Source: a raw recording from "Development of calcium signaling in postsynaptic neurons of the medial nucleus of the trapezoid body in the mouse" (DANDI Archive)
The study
The medial nucleus of the trapezoid body (MNTB) is a relay of glycinergic neurons in the auditory brainstem, each driven by a giant glutamatergic synapse, the calyx of Held. Calcium was imaged in brainstem slices from mice aged one day to three weeks, spanning hearing onset at about day 12, while receptor agonists or trains of electrical stimuli were given, to ask how calcium signalling changes with age.

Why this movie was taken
It is one of many recordings, not chosen for what it shows. Male mouse, postnatal day 7; electrical stimulation listed as 100 Hz, but the file was named 50 Hz when acquired, so the frequency is uncertain. Stimulus times are not stored. Widefield GCaMP fluorescence (brighter when calcium rises). Left: fluorescence, fixed contrast, no bleaching or motion correction. Right: dF/F against each pixel's running 40 s median, after removing a linear trend (black -3.8%, dark grey none, white +11.3%); slow or sustained changes are suppressed. Paired light and dark edges there suggest tissue movement; horizontal bands or uniform shifts may be optical. 97 frames, about 2 s apart, 0 to 192.1 s, every second raw frame of an excerpt (31-223 of 240), pixels binned 4x4. Scale not recorded; the picture may be rotated or mirrored.

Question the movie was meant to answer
Does calcium in MNTB cells change during electrical stimulation at this age, and if so, when, where and in which cells?

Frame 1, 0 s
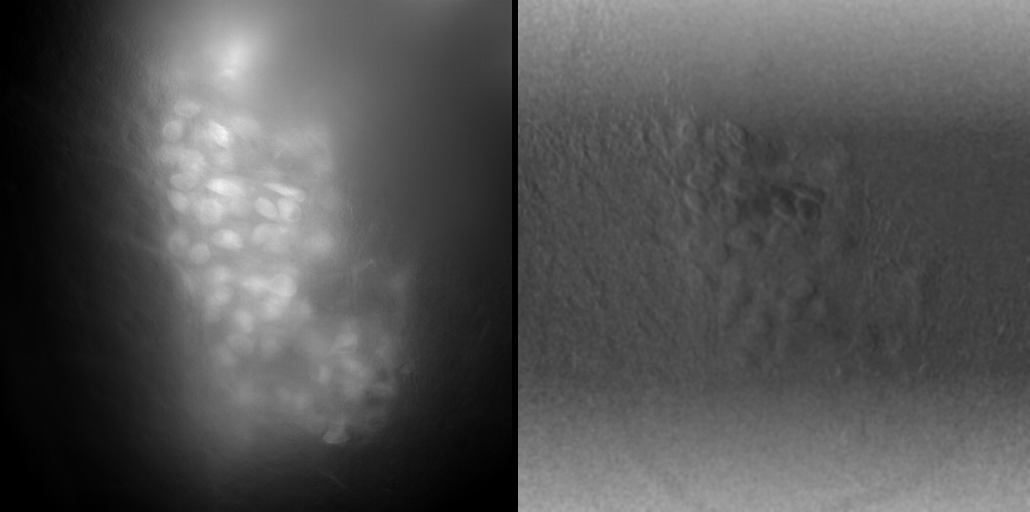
The MNTB principal neurons fill this slice as a compact group of rounded, closely packed cell bodies, and GCaMP in their cytoplasm makes them stand out from the dim neuropil and fibre tracts around them. In this nucleus, each neuron normally receives one calyx of Held, whose glutamate opens AMPA and NMDA receptors. The resulting depolarisation and spikes admit calcium through NMDA receptors and voltage-gated channels, while pumps, exchangers and stores clear it. At postnatal day 7, before hearing onset, the calyx is typically still maturing, with slow, NMDA-rich currents, so a train could load the cell with calcium for seconds. The experiment asks whether stimulated axons do this, and in which neurons.

For now the nucleus shows no clear group response. Cells differ in resting brightness, which may reflect GCaMP expression, depth or resting calcium. A few neurons in the upper middle of the cluster sit slightly below their own running median; they may become brighter soon, but light and dark edges beside them make tissue movement a strong alternative. The brightening above and below the nucleus crosses cell-free tissue in straight bands, so it is probably optical rather than calcium.

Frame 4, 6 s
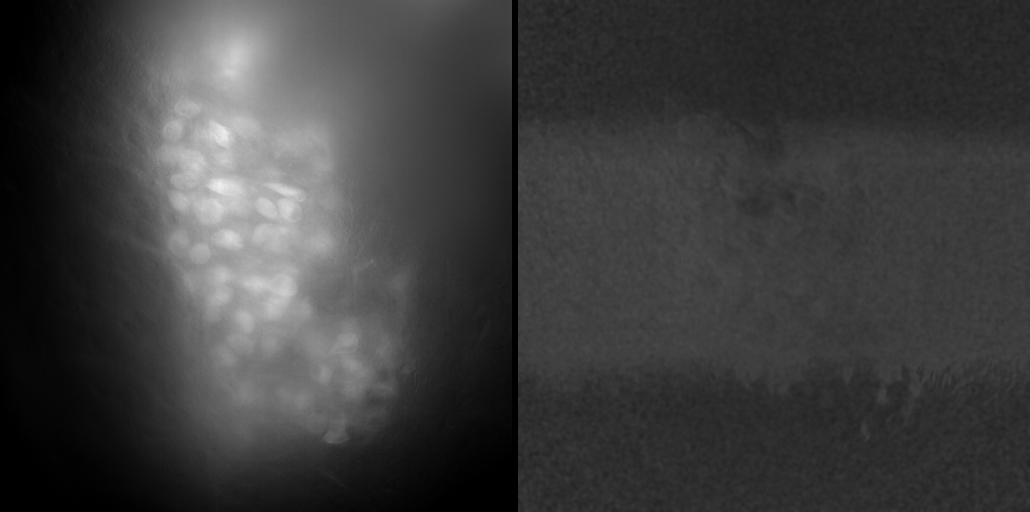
The MNTB neurons stay near their resting calcium over these six seconds, with no somatic rise that would mark a train reaching them. Either no stimulus has arrived yet, or any calcium entry is too small or too brief for frames two seconds apart.

The few neurons in the upper middle of the nucleus remain slightly below their running median at every time point, although the dip grows shallower. The light and dark edges around their neighbours largely fade by 4 s while the dimness still fills whole cell bodies, which weakens sideways tissue movement as its only cause. These cells may be at a low baseline before a later rise, or recovering slowly from earlier activity; a small focus change could also do this. A dim patch at the upper edge of the nucleus appears by 4 s, but it adjoins a band border and is hard to interpret.

The bands outside the nucleus switch from bright to dark across cell-free tissue, supporting an optical origin.

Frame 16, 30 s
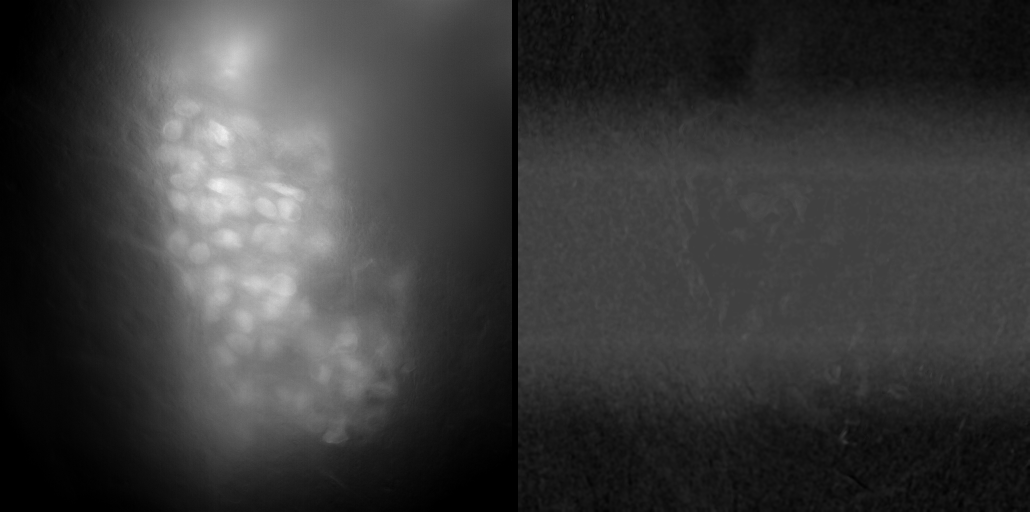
The MNTB neurons still show no calcium response that would mark synaptic drive. Their fluorescence stays nearly constant through 30 s, and no group of cell bodies brightens together and then decays. An effective train at this age would be expected to raise calcium in the neurons whose axons it recruits, so either stimulation has not begun or these cells were not driven hard enough to show it.

The low neurons in the upper middle of the nucleus brighten slowly, and the clearest one gains about 3% relative to the tissue around it between 8 and 30 s. The slice shifts around 14–18 s and then moves back, leaving light and dark edges along many cells and fibres, yet this soma keeps gaining through both directions of the shift. Sideways movement alone therefore fits poorly; a slow rise in resting calcium in one or two cells, or a gradual focus change, remains possible. At the lower end of the nucleus rims stand out instead of whole somata, which does suggest movement.

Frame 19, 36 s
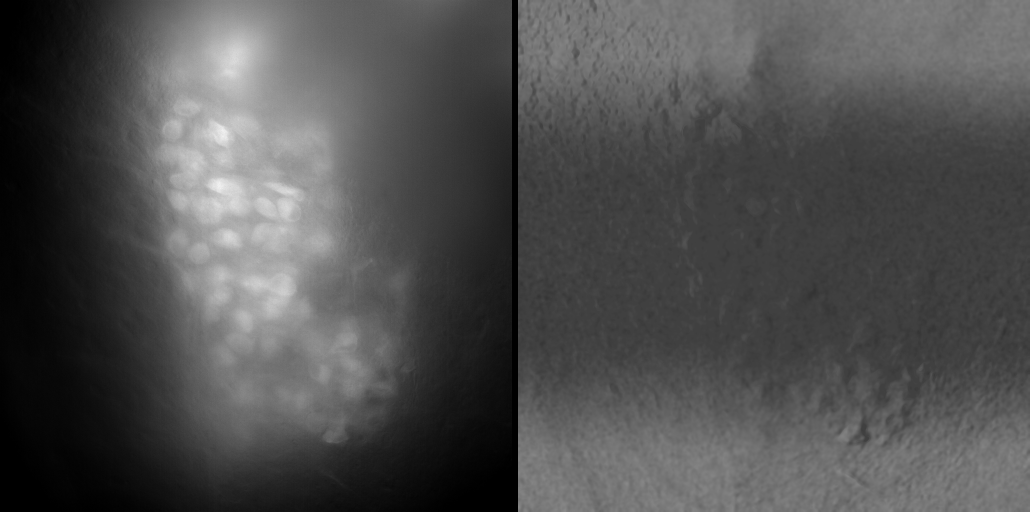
The MNTB neurons still hold their calcium near rest, and none shows the rise and decay expected if a train had driven its calyx. In the central nucleus, the somata stay level with their running median from 32 to 36 s. The upper-middle neurons that had drifted upward do not build on that change: one or two rounded cells remain faintly above their neighbours, too weakly to count as a response.

What changes is the tissue's position. From 34 s, and more strongly at 36 s, neurons at the lower end and upper edge of the nucleus gain paired light and dark sides, as does cell-poor tissue beside the upper edge. Calcium entry should brighten whole somata, so a small shift or focus change of the slice is more likely, perhaps from perfusion or settling. The surrounding bands turn from dark to bright across cells and cell-free tissue alike, so this is probably optical; it could hide a weak response at the nucleus's ends.

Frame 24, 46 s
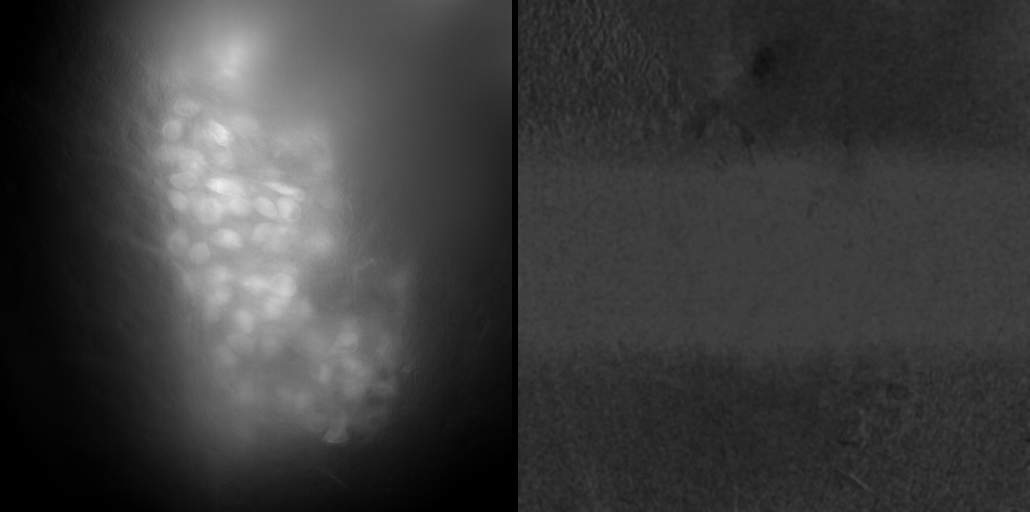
The MNTB neurons remain near resting calcium through 46 s, with no shared rise and decay to indicate that a train has recruited their calyces. The one exception is slight: a single rounded neuron in the upper middle of the nucleus, the one that had brightened slowly since the start, stands faintly above its neighbours from 36 to 42 s. Its dF/F blends in by 44–46 s, but its fluorescence does not fall; it holds its new level, and the running median catches up with it. It has therefore shifted to a slightly higher baseline and not fired off a transient. A small, slow calcium elevation or a focus change could do this, and neither suggests synaptic drive of the group.

The slice seems to settle back: the paired edges on the lower neurons weaken at 38 s and are mostly gone by 40 s, as expected of a brief displacement. A dim patch beside the diffuse glow above the nucleus appears from 40 s and persists, without cell outlines, so out-of-focus tissue probably causes it. The outer bands flip between bright and dark within 2 s across cell-free tissue, too uniformly for neuronal calcium.

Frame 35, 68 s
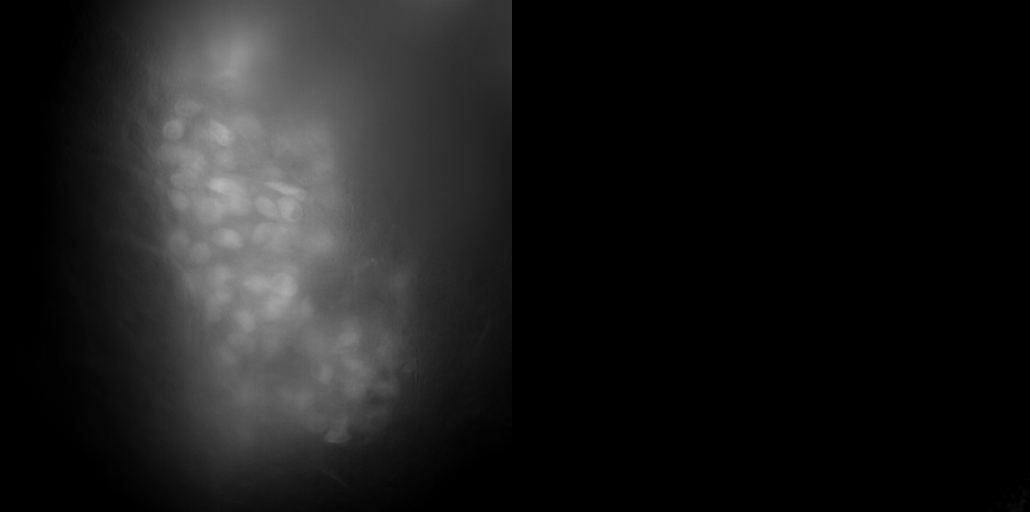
One neuron at the nucleus's upper margin begins to brighten on its own, while the other MNTB neurons give no calcium response up to 66 s. That soma gains about 2–3% relative to its surroundings between 52 and 66 s, and looks dark in dF/F at 56 s only because it is low compared with the rest of its median window. The slice shifts between 50 and 64 s, giving upper and central neurons adjacent light and dark margins, but no other soma there gains as much. A slow calcium rise in this cell is plausible, though a local focus change could contribute.

The abrupt fall at 68 s is not a neuronal event. Somata, neuropil and cell-free tissue dim together within one two-second step, the nucleus by about 12%, while the pattern of brighter and dimmer neurons stays much the same. Pumps and exchangers would act cell by cell, and cells near rest have little calcium to lose, so a drop in excitation light or exposure is far more likely. A small response at 68 s could be hidden. Nothing yet shows calyces being recruited.

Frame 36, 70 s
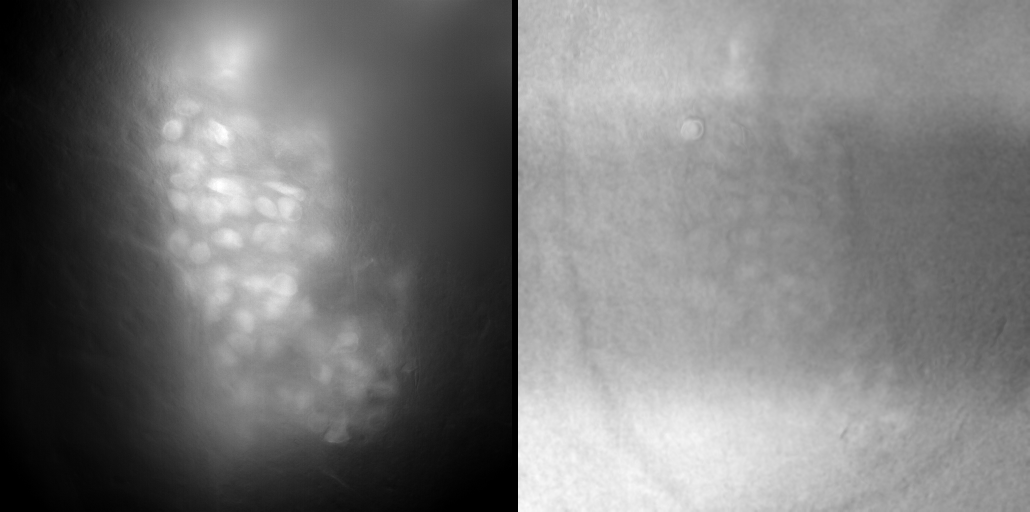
The MNTB neurons come out of the dark moment brighter than they entered it: the nucleus, neuropil and cell-free tissue together overshoot their 66 s level, the nucleus by about 6%, within one two-second step. GCaMP signals and calcium pumps would not restore every cell and the background at once, so the light reaching the slice has probably both returned and changed. The excess is large beyond the lower end of the nucleus and above it, and weak on one flank, without following cell outlines. Whether calcium rose during the dark moment cannot be recovered.

One neuron, the upper-margin cell that had begun to brighten before the dimming, now stands out clearly. Its whole rounded soma is above its running median, and it has gained more than the tissue around it. A filled soma suggests a calcium rise in that cell alone, perhaps from spontaneous firing or slow calcium loading; its sharp, uneven rim leaves some room for a small shift or focus change. A few central somata are only faintly lighter. The diffuse glow above the nucleus brightens too, without cell outlines, so it does not point to synaptic drive.

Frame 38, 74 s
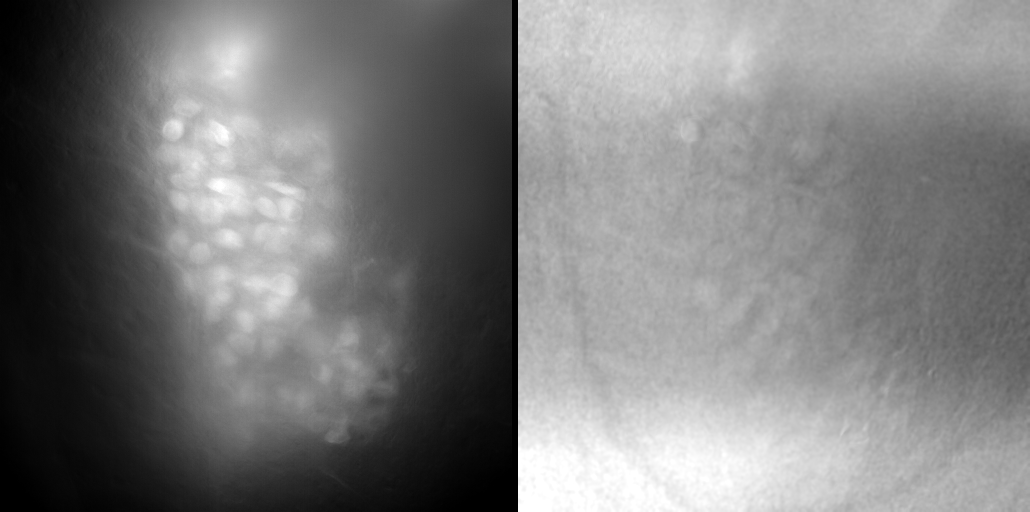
The single neuron at the nucleus's upper margin keeps brightening. Its dF/F looks weaker and softer at 74 s than at 70–72 s, but its fluorescence gains a further 2–3% on its surroundings from 70 to 74 s; the running median has begun to absorb the rise. The cell is therefore accumulating signal over many seconds and not clearing calcium after a burst. Sustained firing, failing clearance or leak through a damaged membrane could load one neuron this way, while its neighbours do not join it. A focus change remains possible because a neighbour shows an edge of its own at 72 s.

The rest of the nucleus stays at the raised level reached at 70 s without decaying, together with cell-free tissue, which fits a change of light better than calcium. Several central somata are faintly light at 72 s but blur into streaked light and dark edges by 74 s, as do cells and fibres toward the lower end, which suggests a slight movement. There is still no group rise and decay to mark an effective train.

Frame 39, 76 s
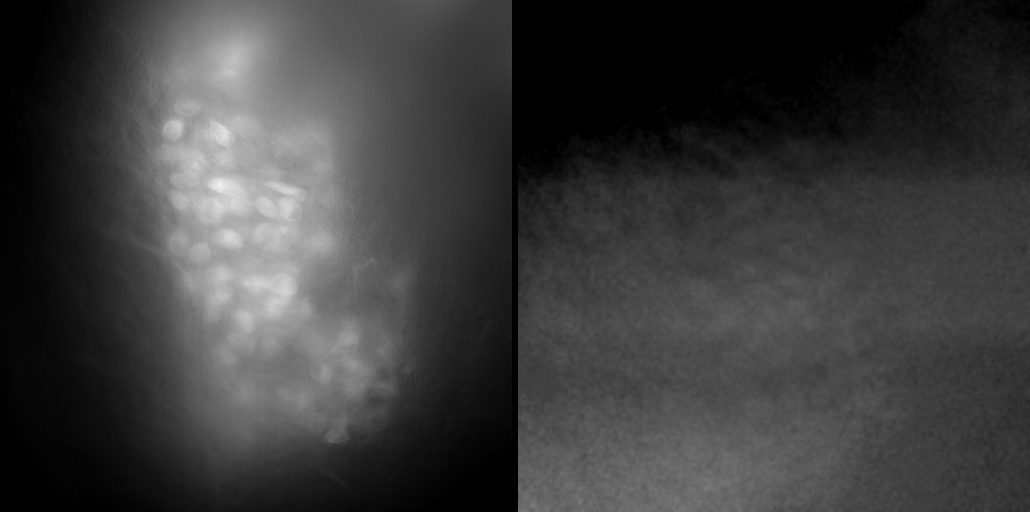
The MNTB neurons show no calcium event of their own here; the raised light of 70–74 s ends within one two-second step. Somata, neuropil and cell-free tissue fall together, and the nucleus, about 5% dimmer than at 74 s, comes back to within about 1% of its level before the first dimming. The loss is steepest above the nucleus, which drops below that earlier level, and least in the centre. Calcium clearance would follow cell outlines, so uneven excitation light or exposure is the likelier cause. The lighter level at 70–74 s was thus largely an optical offset and not raised calcium.

The neuron at the upper margin is barely lighter than its surroundings in dF/F, with a thin dark edge on one side, yet in fluorescence it keeps the whole of its gain. Its brightening is sustained and has not decayed. No cluster of somata stands out to suggest recruited calyces, although a weak response could be hidden by the change in light.

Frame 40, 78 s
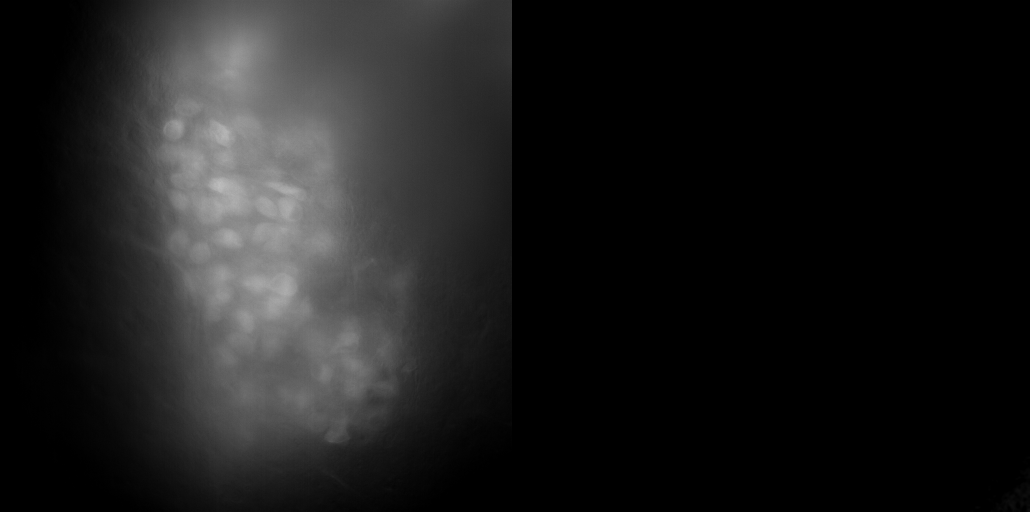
The MNTB neurons give no readable calcium signal at 78 s, because the light reaching or collected from the slice has dropped again, as at 68 s. Somata, neuropil and cell-free tissue all lose much of their fluorescence within two seconds, and dF/F falls below its range almost everywhere. The same neurons remain the brighter ones, including the cell at the upper margin, so no subset has obviously gained or lost calcium relative to its neighbours. Clearance by pumps and exchangers could not darken cell-free tissue equally, and neurons near rest have little calcium left to clear.

The partial loss at 76 s, steepest above the nucleus, now looks like the start of this dimming or a smaller episode of the same instability. A repeat about ten seconds after the first favours an unsteady lamp or exposure; a link to the stimulus protocol is possible but unsupported. A modest response to recruited calyces could be hidden here, so this frame is no evidence against one.

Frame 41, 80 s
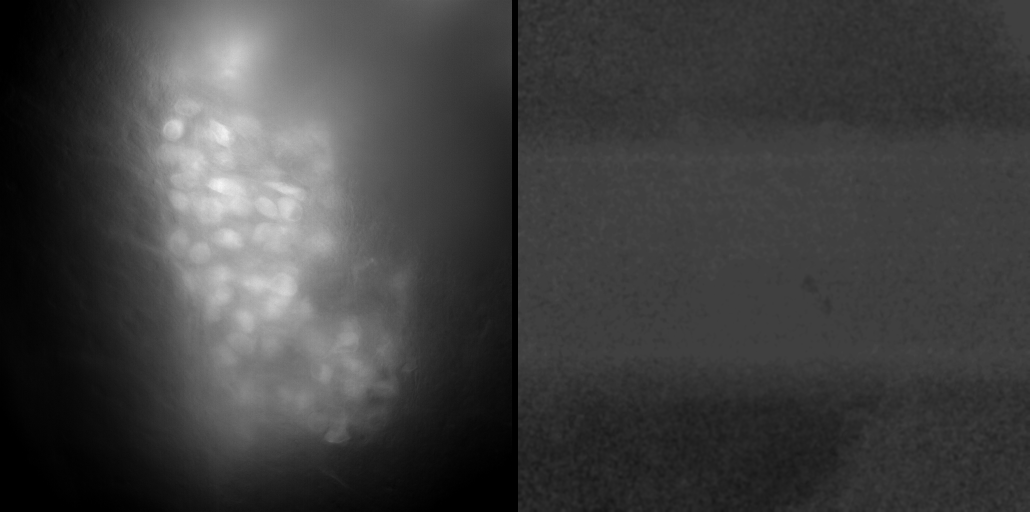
The MNTB neurons come out of the dark moment at their usual fluorescence, with no raised calcium left behind by a train. Across the centre of the nucleus, somata, neuropil and cell-free tissue all sit almost level with their running median and within about 2% of their brightness at 66 s, so whole-field light was restored rather than calcium refilling cells. A strong group response starting in the dimming should still be decaying two seconds later, given GCaMP's slow kinetics; a small or brief one could have been missed.

The neuron at the upper margin is the exception. It looks only just lighter than its surroundings in dF/F because the running median has caught up, but its fluorescence has stepped to a new level, roughly 4–5% higher relative to its surroundings than at 66 s, and stays there. That is slow, lasting loading of one cell or a focus change, not a brief transient. Two small spots in the lower-middle nucleus look slightly below their median, but those somata hold the same brightness relative to the tissue around them, so they show no calcium dip. The weaker light above and below the nucleus again crosses cell-free tissue and is probably optical.

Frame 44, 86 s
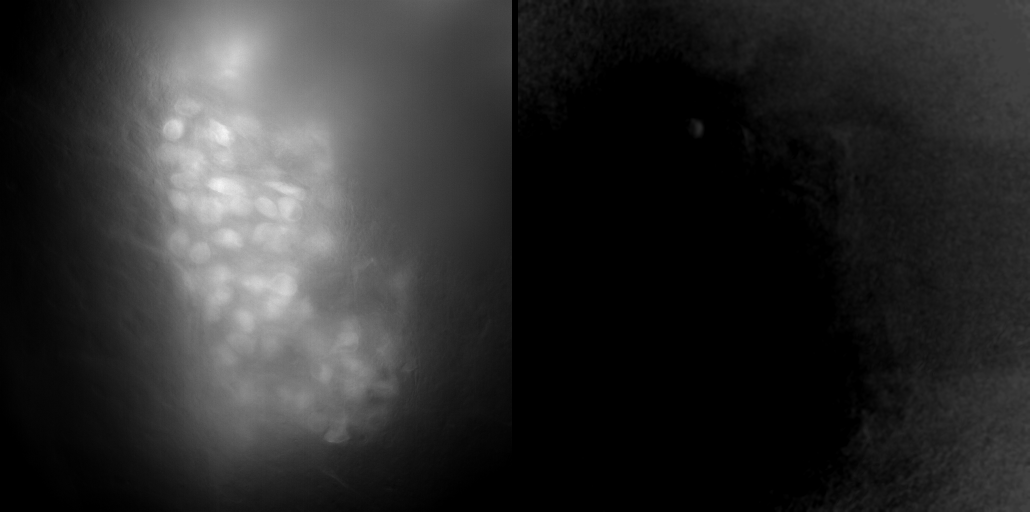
The MNTB neurons hold their calcium steady from 80 to 86 s. Although most of the nucleus falls below the dF/F range at 86 s, its fluorescence does not fall: somata, neuropil and cell-poor tissue stay within about half a percent of their 80 s brightness. The apparent deficit comes from a running median raised by brighter frames elsewhere in its window, so it is neither lost light nor calcium clearance. This differs from the 68 and 78 s episodes, when the fluorescence itself dropped by about 12%. It also explains why the deficit is uneven and partly follows the nucleus, since the baseline differs from place to place.

The upper-margin neuron, the cell that brightened between about 52 and 76 s, shows as a crescent above the surrounding darkness, but it too is steady and keeps its higher level. No synaptic response is visible, and with fluorescence flat across the nucleus a substantial one up to 86 s would have shown.

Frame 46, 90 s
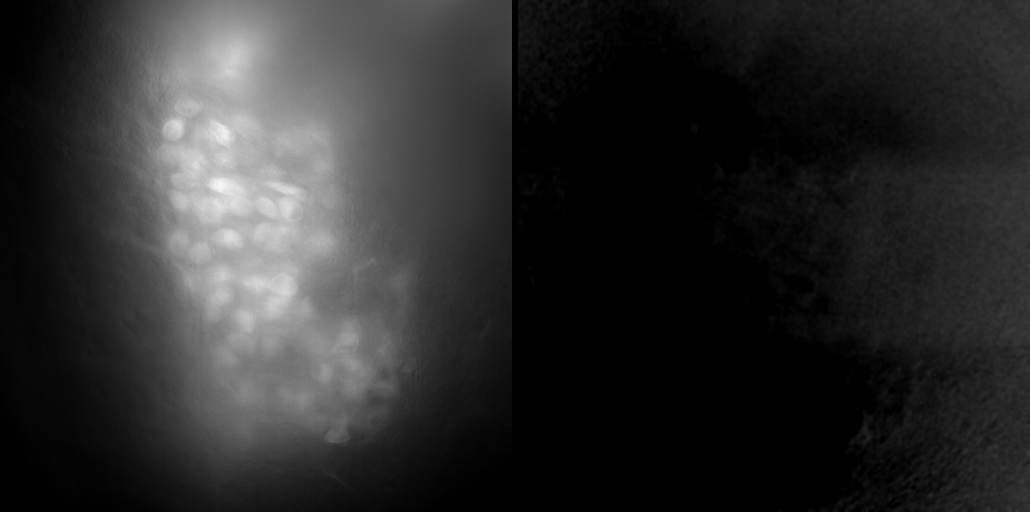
The MNTB neurons keep a steady calcium level to 88 s, and the first small brightening comes at 90 s. Most of the nucleus still lies below the dF/F range, but its fluorescence is unchanged at 88 s and about 1% higher at 90 s, so the dark area marks a high running median and not a dimming. The somata keep their relative brightness, and no subset gains or clears calcium.

The rise at 90 s covers the middle of the nucleus together with cell-poor tissue on both sides, and ends at straight horizontal edges. Calcium would follow cells and fibres, so most of this step is probably a change of light during the exposure; the start of a calcium rise within it cannot be excluded.

The upper-margin neuron's crescent shrinks to a speck by 88 s and nearly vanishes by 90 s in dF/F, yet its fluorescence stays at the higher level it had reached. The cell has not cleared calcium; only the baseline against which it is compared has moved.

